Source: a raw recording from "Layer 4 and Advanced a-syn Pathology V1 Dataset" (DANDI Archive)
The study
The authors injected alpha-synuclein preformed fibrils, which seed Lewy-like aggregates, into mouse primary visual cortex (V1) and imaged neuronal calcium in vivo, in layer 4 at 3-6 months and in another mouse line at a later stage.

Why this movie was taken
It is one of many runs collected to follow V1 activity over months. Live Scnn1a-Cre:GCaMP8s mouse 1807, 4 months after injection; fibrils or control is not stated. GCaMP8s, mainly in layer 4 excitatory neurons, brightens when they fire; it does not label aggregates. Two-photon, one plane, depth not given. Left: fluorescence, fixed contrast. Right: dF/F of the same field against each pixel's 30th percentile in this clip, 0% (black) to +72% (white); fine speckle is noise, embossed edges are motion. "DG" is read as drifting gratings; stimulus times are not stored. Raw rate 10 Hz, 4 frames averaged, so 0.4 s per frame, 150 frames, 0-59.6 s; an excerpt (raw frames 12-611 of 1500). Rigidly aligned (largest shift 1 px), smoothed, bleaching not corrected. Scale not recorded; the picture may be rotated or mirrored. The clip was not chosen for its content and may be uneventful.

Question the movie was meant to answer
Which labelled cells, if any, change in brightness during the run, when, and are changes shared across the field or separate?

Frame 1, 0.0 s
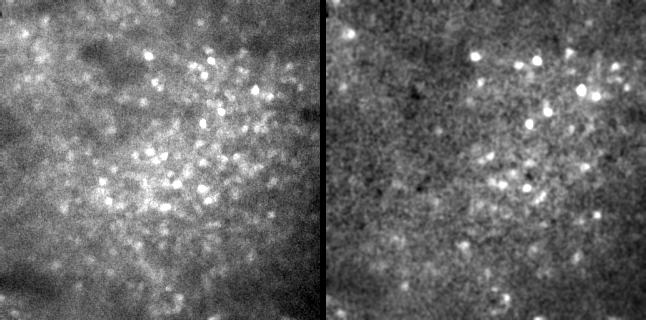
The labelled cells are mainly layer 4 excitatory neurons of mouse V1, the main cortical recipients of visual input from the thalamus. When thalamic and recurrent excitation drives them to spike, voltage-gated channels admit calcium, GCaMP8s binds it and brightens, and the signal then decays over a few tenths of a second or longer as calcium is pumped out. In other mice most layer 4 neurons respond to drifting gratings, each favouring certain directions (PMC7092962), and the surrounding axons and dendrites respond too (PMC5519560), so both a shared signal and changing sets of bright cells are possible. The wider question is whether seeded alpha-synuclein pathology alters this activity; the reporter cannot show aggregates, and this animal's treatment is unknown.

The network is already active, with about twenty compact somata well above their own baselines, several at or beyond the +72% ceiling. They stand out from neighbours and neuropil that are themselves raised by roughly 25%, so shared activity, unbleached indicator or both lift the whole field. The brightest cells are scattered among weaker ones, as expected from the intermixed tuning of rodent V1. Some bright cells in the raw fluorescence have little dF/F beyond this shared level, so their brightness probably reflects high expression or resting calcium rather than current firing. Dark, cell-poor patches are probably blood vessels or their shadows. One frame cannot separate a grating response from spontaneous firing.

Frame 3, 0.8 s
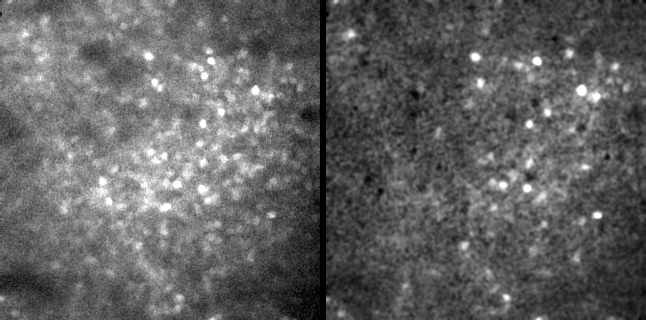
Part of the initially active group is winding down, while a few neurons keep going or join in. An upper-row soma, one at the upper right and, more modestly, the central pair lose signal over 0.8 s, beyond a slight fall shared by the whole field. The main somata of the lower cluster largely hold. This pace fits calcium being cleared and GCaMP8s releasing it after firing slows or stops, so the fading cells were probably caught late in a burst that began before the excerpt.

The neurons do not all follow that course. The brightest soma and a few others stay near the display ceiling, which suggests continued spiking, although clipping could hide a partial decay. Two cells rise instead: slightly in one below the bright upper-left soma of the active group, and strongly in one beyond its lower edge, which brightens in raw fluorescence too, so calcium is probably still entering them. Opposite changes within one field argue against focus drift or bleaching as the sole cause, and suggest partly separate drive to each cell. Whether a grating changed or ended is unknown.

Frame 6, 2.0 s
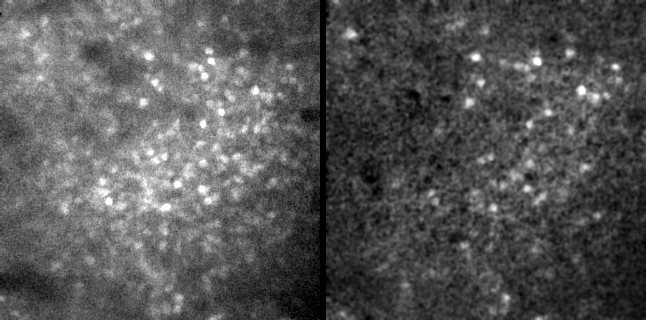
The ensemble keeps winding down, but its neurons stop at different times. The soma beyond the lower edge, which was rising at 0.8 s, is still bright at 1.2 s and has lost about half of its own signal by 2.0 s. Its neighbour below the upper-left soma also begins to dim, so both probably fired bursts and are now clearing calcium, though neither is back to baseline. In the lower cluster, one cell loses much of its signal by 1.2 s while the soma beside it declines more gradually, consistent with different stopping times or residual spiking.

One neuron runs against the trend: just below that upper-left pair, a weakly active soma brightens from 1.2 s, is clear by 1.6 s and stays up in both fluorescence and dF/F, so it has probably begun firing more strongly as its neighbours quieten. The brightest soma remains active, though less strongly. The diffuse signal between somata also falls, by about a quarter of its initial elevation, perhaps because local axons and dendrites are less active, though bleaching could contribute.

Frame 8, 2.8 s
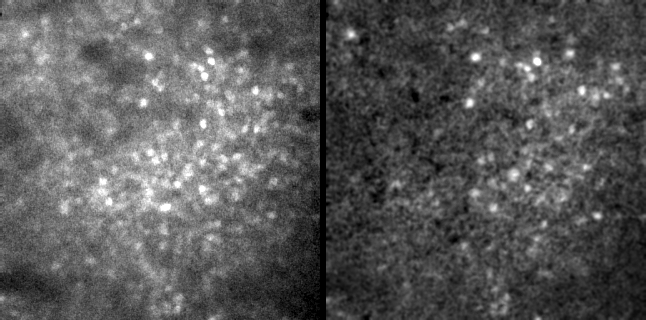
The active ensemble is now turning over rather than simply winding down, with some neurons dropping out as others join. The brightest soma loses its saturated signal by 2.4 s, and one between it and the centre dims toward its surroundings at 2.8 s. The neuron below the upper-left soma keeps decaying, as expected if calcium is being cleared after spiking slows.

Meanwhile, a cell in the lower cluster climbs from a faint signal through 2.4 s to a clear, broad one at 2.8 s. The soma at the group's lower edge, which had lost half of its signal by 2.0 s, brightens again, so it has probably fired a second burst. Two small cells beside the persistently bright upper-centre neuron also brighten, the lower one only slightly. The late starter below the upper-left pair stays high, so its firing has probably continued or recurred.

The diffuse signal rises a little at 2.8 s and may add to several of these increases, but the staggered changes still favour cell-specific drive over one shared event. A changing grating or spontaneous activity could each produce this handover.

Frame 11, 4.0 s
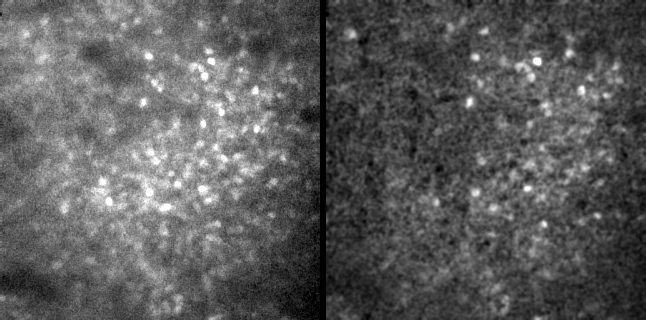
The handover continues, now clearest within the lower cluster, where adjacent neurons follow opposite courses. The broad soma that had just peaked at 2.8 s fades stepwise and is barely above its surroundings by 4.0 s, so its firing was probably brief and calcium is being cleared. Its close neighbour, only modestly active at 2.8 s, brightens sharply by 3.2 s and stays high, which suggests sustained or repeated spiking. A third soma on the cluster's left side strengthens by 3.6 s and also brightens in raw fluorescence, while a small cell below the cluster becomes clearer by 4.0 s.

The lower-edge soma dips at 3.2 s and partly recovers by 4.0 s, which again suggests repeated bursts, and the upper-left soma is only slightly weaker. The persistently bright upper-centre neuron and the late starter remain active, so their calcium elevation outlasts these shorter transients.

Such divergence between near neighbours fits intermixed tuning or separate synaptic drive, and argues against a field-wide change in focus. It still cannot distinguish grating responses from spontaneous activity.

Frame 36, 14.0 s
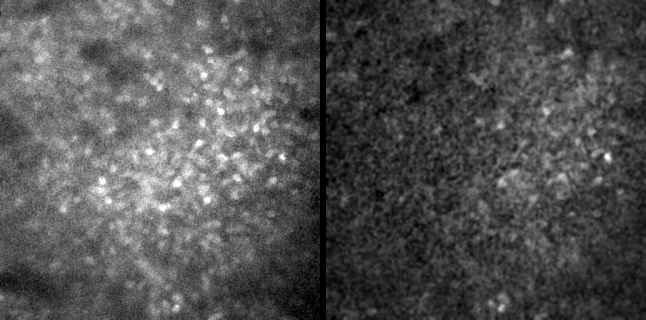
By 14.0 s the ensemble bright at 4.0 s has largely fallen quiet and a smaller, weaker one has taken its place. It does not simply fade: until about 8 s new neurons keep joining, including one far up the field from 6.4 s, one at the lower left of the cell-rich region, another near its centre around 8.4-8.8 s, and the upper of two adjacent right-flank neurons, which peaks at about 7.6 s. The late starter and the lower-cluster neuron that had stayed high at 4.0 s are near their surroundings by 10.0 s. The bright upper-centre neuron is still elevated at 10.4 s but is lost by 12.0 s. The lower right-flank neuron saturates at about 10.0 s and then fades by 11.2 s, whereas its neighbour dims and brightens again at 13.6-14.0 s, which fits independent, repeated bursts.

The whole field, cell-poor areas included, crests at 10.0 s, falls by about 12% within 0.4 s at 12.0 s and rises again to 14.0 s. The layout of somata hardly changes and the loss is proportional to fluorescence, so a shared fall and return of activity in axons, dendrites and cells explains it better than a focus shift or added background light, although a change in excitation cannot be excluded. Cell-poor areas also contain labelled processes, so their dimming does not argue against this. Without stimulus times, neither change can be tied to a grating.

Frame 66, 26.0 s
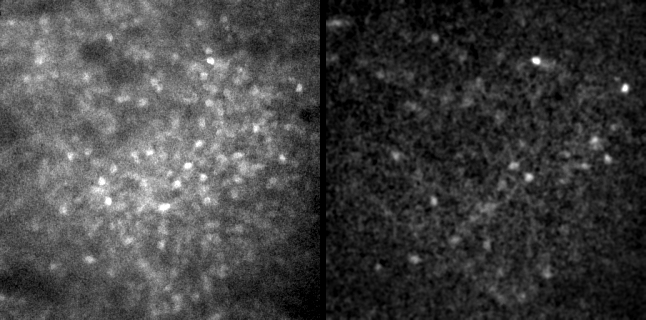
The network is now recruited in waves, and some of its neurons fire again with each one. The diffuse signal sinks below baseline at about 16-17 s, rises to crests near 18 and 22 s, and is rising again at 26.0 s, spacing close to the 4 s that separated the crests at 10 and 14 s. Around 18.4 s a row of somata low in the cell-rich region, the right-flank neuron and the right-edge neuron brighten together. By 22.0 s roughly fifteen scattered somata are well above baseline, and most weaken by 23.2-24.0 s, consistent with calcium clearance after a burst. The right-edge neuron follows the waves, bright near 18.4, 22.4 and 26.0 s and strongest last, while the lower central cell and the flank neuron recover only partly.

Others keep their own timing. The upper-centre neuron of the first ensemble is active again from about 20 s and stays very bright, suggesting sustained spiking, whereas another farther up peaks around 23.6-24.4 s and is nearly gone by 25.6 s.

The cells rise and fall with the diffuse signal, more than it does and in different combinations, so common input to processes and somata is likely; a focus shift would not repeat in this way. A grating cycle of about 4 s is a plausible source, and a slow internal rhythm is the main alternative.

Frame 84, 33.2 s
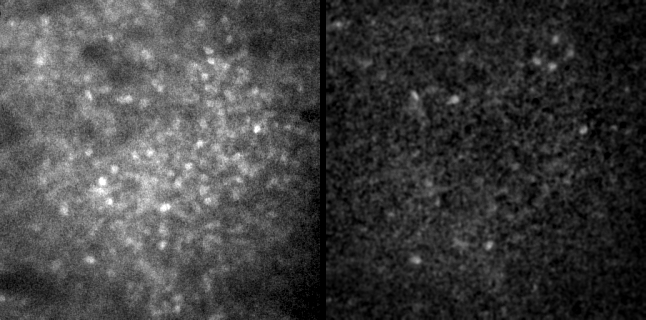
The ensemble active at 26.0 s has mostly fallen quiet, and a smaller, weaker set of neurons has replaced it. The right-edge neuron and the central pair are near baseline by about 29.2 s and are not seen clearly recovering, so their firing has probably stopped and calcium has been cleared. The upper-centre neuron loses much of its signal but keeps a faint one, perhaps from residual spiking.

Recruitment is again staggered. Two upper-left neurons are elevated at 30.4 s: the farther one fades after 30.8 s, while the other remains detectable through the later dips. Its neighbour, a right-flank soma and a lower neuron that was weakly active at 26.0 s become clear at 32.8-33.2 s. One cell just above the upper-centre neuron rises sharply at 32.8 s, more than its neighbours, so it has probably fired too.

The diffuse signal sinks at 27.6-29.2 s, crests at 30.4 s, sinks at 31.2-32.0 s and crests again at 33.2 s. The arrangement of somata is unchanged in the troughs, and far more cells rise than fall on the way back up, so these swings probably reflect shared rises and pauses in network activity more than focus. They keep roughly the earlier spacing, as a repeating stimulus could impose, but no individual grating response can be identified.

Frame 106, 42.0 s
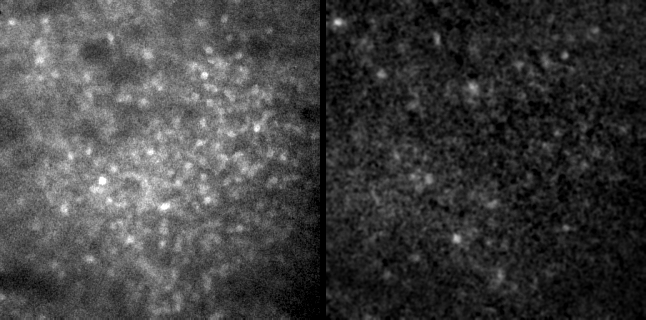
By 42.0 s most of the neurons active at 33.2 s have fallen quiet, including the two upper-left ones, and another sparse, mostly weak set has replaced them. The clearest handover is between two neighbours low in the field. The right-hand one quietens by about 34.4-35.6 s, fires again from 36 s to a peak at 38.4 s, and fades through 42.0 s. The left-hand one is not evident at 40.8 s but is clear at 41.6-42.0 s. The first fades while the field brightens, so its firing has probably ended and calcium is being cleared.

Other cells keep their own timing. A neuron near the right-centre fires briefly at about 37.2 s. One at the upper-left margin is above baseline at 38.0 s, remains detectable through the dip and peaks at 41.6 s, so repeated or sustained spiking is likely.

The diffuse signal crests at about 37 s, sinks to 40.0 s and crests again at 41.6 s, still roughly 4 s apart. Many more cells gain than lose signal in this last rise, so shared recruitment is likely, although slight changes in the pattern of somata at 40.0 s allow some focus change. The brightest soma in raw fluorescence only rises by as much as its surroundings, so it shows no burst of its own. No individual grating response can be assigned.

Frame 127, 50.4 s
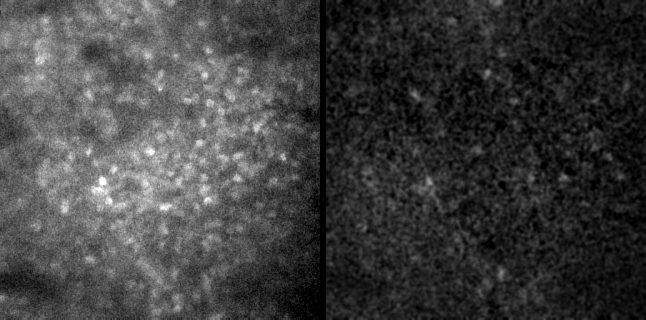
The ensemble of 42.0 s has largely fallen quiet, a weaker set has come and gone, and only a few neurons now rise clearly above a weakly active network. After a trough at 43.6-44.0 s, the diffuse signal crests at about 45-46 s with roughly ten weakly active somata, mostly in the upper left and low in the field. The low left-hand neuron decays by 44.0 s, is raised again at 45.2-46.4 s and is lost at 46.8 s, so it has probably fired a second burst in step with this crest.

A neuron in the upper-left part of the field brightens to a peak at 44.8 s and then keeps a local signal above its surroundings to 50.4 s. It stands out through the deepest trough (47.6-49.2 s), when almost all its neighbours and the cell-poor areas drop below baseline, so sustained or repeated spiking is likely. A cell near the top also stays raised until about 48.8 s.

The diffuse signal falls by about 12% within 0.4 s at 47.6 s and returns at 50.0-50.4 s. The brightest soma returns by no more than its surroundings and the layout of somata is unchanged, so a shared return of activity is more likely than refocusing, though a change in excitation remains possible. A weak soma in the upper centre appears only at 50.4 s, too briefly to interpret. No individual grating response can be assigned.

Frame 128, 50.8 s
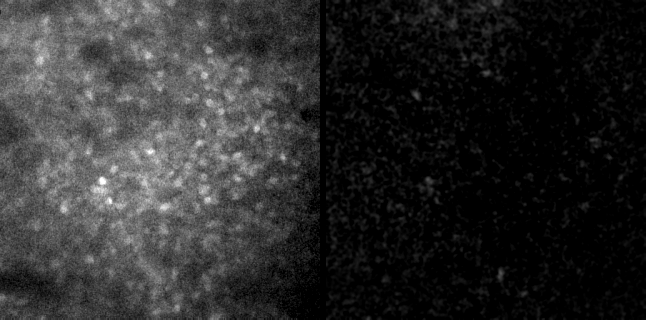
No new ensemble can be recognised at 50.8 s: the diffuse signal falls back to about baseline within 0.4 s, reversing the recovery seen at 50.4 s, so the shared activity of that crest was brief. Cell-poor areas dim along with the neurons, as expected if labelled axons and dendrites there share the change, and the loss leaves the centre and right slightly lower than the top and left. A single frame cannot separate reduced network activity from a small change in focus or excitation.

The brightest soma holds more of its rise than its surroundings do, so it may carry some calcium signal of its own. Three other neurons remain faintly above baseline: one low in the field, the upper-left one, and the upper-centre one first seen at 50.4 s. Their calcium is probably still raised, but one frame cannot separate continued spiking from slow clearance.

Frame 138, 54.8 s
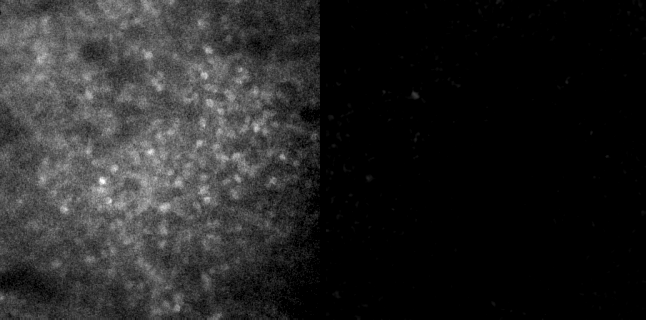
Nearly all labelled neurons show no detectable activity, and only two neighbours in the upper-left part of the field show signals of their own. The neuron followed since 44.8 s dims at 51.6 s without losing all of its local signal, while a soma to its left has become active from 51.2 s. The left one fades by 53.2 s. The original strengthens again at about 52.8-54.4 s and weakens slightly by 54.8 s. It stays up at 54.0 s as the diffuse signal around it falls, so renewed spiking followed by calcium clearance is likely.

The low and upper-centre neurons faintly visible at 50.8 s are lost by 51.6 s, during another field-wide drop, so the end of their firing cannot be timed. Partial recoveries at 52.8-53.6 s recruit no clear ensemble, so the shared signal is weaker here than in earlier waves. Somata remain visible in raw fluorescence, in the same arrangement. The dF/F baseline comes from the whole clip, so bleaching would push these late values down, and the empty dF/F does not prove silence.

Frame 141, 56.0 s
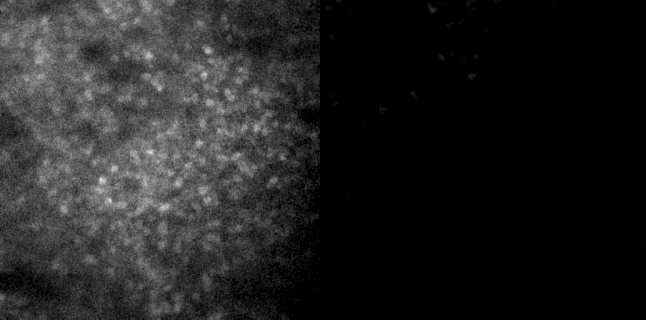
No new strong ensemble forms. Instead, a few weakly active neurons along the upper part of the field emerge during a brief recovery of the shared signal. At 55.2-55.6 s most of the field returns close to baseline; one upper-centre soma rises modestly above it, and at 55.6 s the far-up neuron seen in earlier ensembles flashes for a single frame. By 56.0 s the field has dropped by about 13% in 0.4 s, most deeply in its centre, right and lower parts. The upper-centre soma stays faintly visible and the one to its lower right is clearer than before, so weak spiking of their own is likely. The brightest soma falls only as much as its surroundings, and the layout of somata hardly changes, so a pause in shared activity or a change in excitation accounts for the drop at least as well as a focus shift. Its uneven depth would not be expected from a simple loss of light.

The upper-left pair is again faintly detectable at 55.2 and 56.0 s, so some calcium may remain raised in both neurons. A soma low in the field appears only at 55.6 s, too briefly to interpret. Nothing here identifies a grating response.

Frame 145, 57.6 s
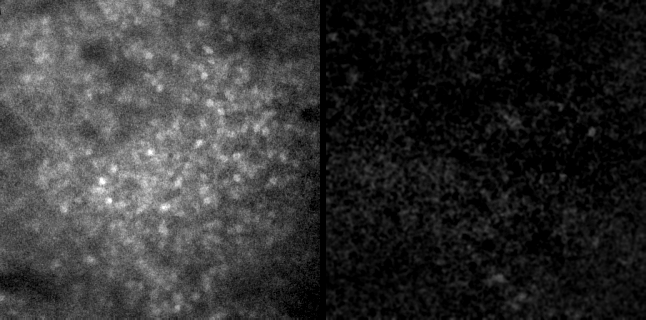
The shared signal returns at 57.6 s without any clear ensemble, so the layer 4 neurons probably remain only weakly active individually. Nearly the whole field stays below baseline through 57.2 s, then rises by about 15% to around baseline within one frame. Cells and cell-poor areas brighten in proportion, which fits a shared return of activity in axons, dendrites and somata. The timing is roughly as expected from the earlier waves, though a change in excitation could look similar.

The upper-left pair keeps a faint signal through much of the dip, with the left neuron last evident at 56.8 s and the right one at 57.2 s. Neither stands out once the field recovers, so calcium has probably been largely cleared. The upper-centre somata have also faded, as expected after brief transients.

One right-flank neuron is faintly detectable from 56.8 s, before the general recovery, and is clearer at 57.6 s. Weak spiking of its own is plausible. Faint central and low spots appear only at 57.6 s, too briefly to interpret.

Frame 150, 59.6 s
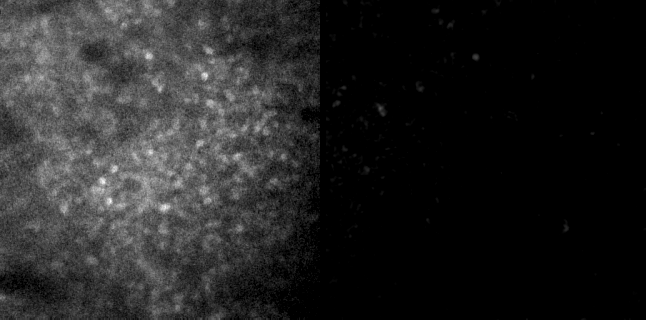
Layer 4 stays weakly active to the end of the clip, with a few neurons showing small, separately timed signals and no new ensemble. The low and central spots seen at 57.6 s, then too brief to interpret, now look like real weak transients. The low neuron strengthens to about 58.4 s and fades by 59.2 s, while the central one lingers to 58.8 s. A lower-right neuron appears at 58.0 s and is still detectable at 59.6 s, after its surroundings have fallen below baseline, so sparse spiking of its own is plausible. The right-flank neuron also keeps a small local signal; its apparent weakening follows the shared fall.

The shared signal falls over the centre and right first, then almost everywhere at 59.6 s. Against that fall, the upper-left soma of the first ensemble rises over the last three frames, and the left neuron of the upper-left pair brightens at 59.2 s, so both may be starting to fire again. Overall, activity is strongest early in the clip and comes in shared waves, with different neurons prominent in each. No individual grating response can be identified.

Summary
In V1, thalamic and recurrent excitation makes layer 4 neurons spike. Calcium enters, GCaMP8s brightens, and the signal decays as calcium is cleared. About twenty scattered somata stood out at 0 s above a field that was itself raised by about 25%. Some faded within 2-4 s while others joined until about 8 s, and near neighbours often took opposite courses. By 12 s that ensemble was largely quiet. From about 10 s activity came in waves roughly 4 s apart, with crests near 10, 14, 18, 22, 26, 30, 33, 37, 42, 45, 50 and 58 s, and none clear near 54 s. Different cells were prominent in each, most numerous around 22 s. After about 47 s only isolated weak transients rose above the shared signal.

The upper-centre neuron was active in two long episodes, about 0-11 s (near saturation until about 8 s) and 20-28 s, with a fainter tail to about 36 s. The kymograph's vertical dark bands are the troughs between waves. The slow fall in fluorescence, about a quarter over the clip, probably mixes bleaching with declining activity.

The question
Cells change brightness both separately and together. The opposite courses of neighbours at 0.8-4.0 s, and the handover between two low neurons at 38.4-42.0 s, are the best evidence for separate drive. The shared part swings by about 5% around a slow trend. The main troughs are at 12.0-12.8, 16.0-16.8, 27.6-29.2, 31.2-32.0, 36.4, 40.0, 43.6-44.0, 47.6-49.2, 51.6-54.8 and 56.0-57.2 s. In most of them the layout of somata is unchanged, and dim and bright areas change in proportion, so focus or added background light is not the likely main cause. Rises of individual cells also cluster in time within the 4 s cycle; the right-edge neuron, for example, peaks near 18.4, 22.4 and 26.4 s. A similar rhythm of about 4 s appears in three other DG runs, two from this mouse and one from another, but not in a fourth. A repeating visual stimulus is therefore the most economical explanation, and other V1 work has used 2 s of grey followed by 2 s of grating (PMC10060165). Neuropil is known to respond reliably to gratings (PMC5519560). A slow brain rhythm or a periodic change in excitation is not excluded. Without stimulus times, treatment or a control, the movie cannot assign responses to gratings or show any effect of alpha-synuclein.

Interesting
First, the shared 4 s rhythm is the strongest structure after the first 10 s. I am fairly confident of the rhythm and moderately confident that it is visually driven. Stimulus timestamps, or a run in darkness, would settle it.

Second, the upper-centre neuron's elevations last many seconds, across several waves. This could mean sustained or repeated firing, strong drive by successive stimuli, or slow calcium clearance. I am confident of the two episodes, but not of the cause. Stimulus timing and targeted cell-attached recording would separate these.

Third, adjacent neurons in the lower cluster handed activity over at 2.8-4.0 s, as did the low pair later. Different tuning is likely, while mutual inhibition through interneurons is speculative. Confidence in the divergence is moderate to high. Repeated known directions, pairwise correlations and interneuron silencing would test it.

Fourth, a few somata, including two on the lower left of the cell-rich region, stay bright in raw fluorescence through 59.6 s and mostly just follow the shared signal. High expression, raised resting calcium or unhealthy cells could explain this, as could steady firing, which a within-clip baseline would hide. Confidence in the cause is low. A ratiometric or lifetime calcium measurement, followed by phospho-synuclein staining of the same cells, could test it.

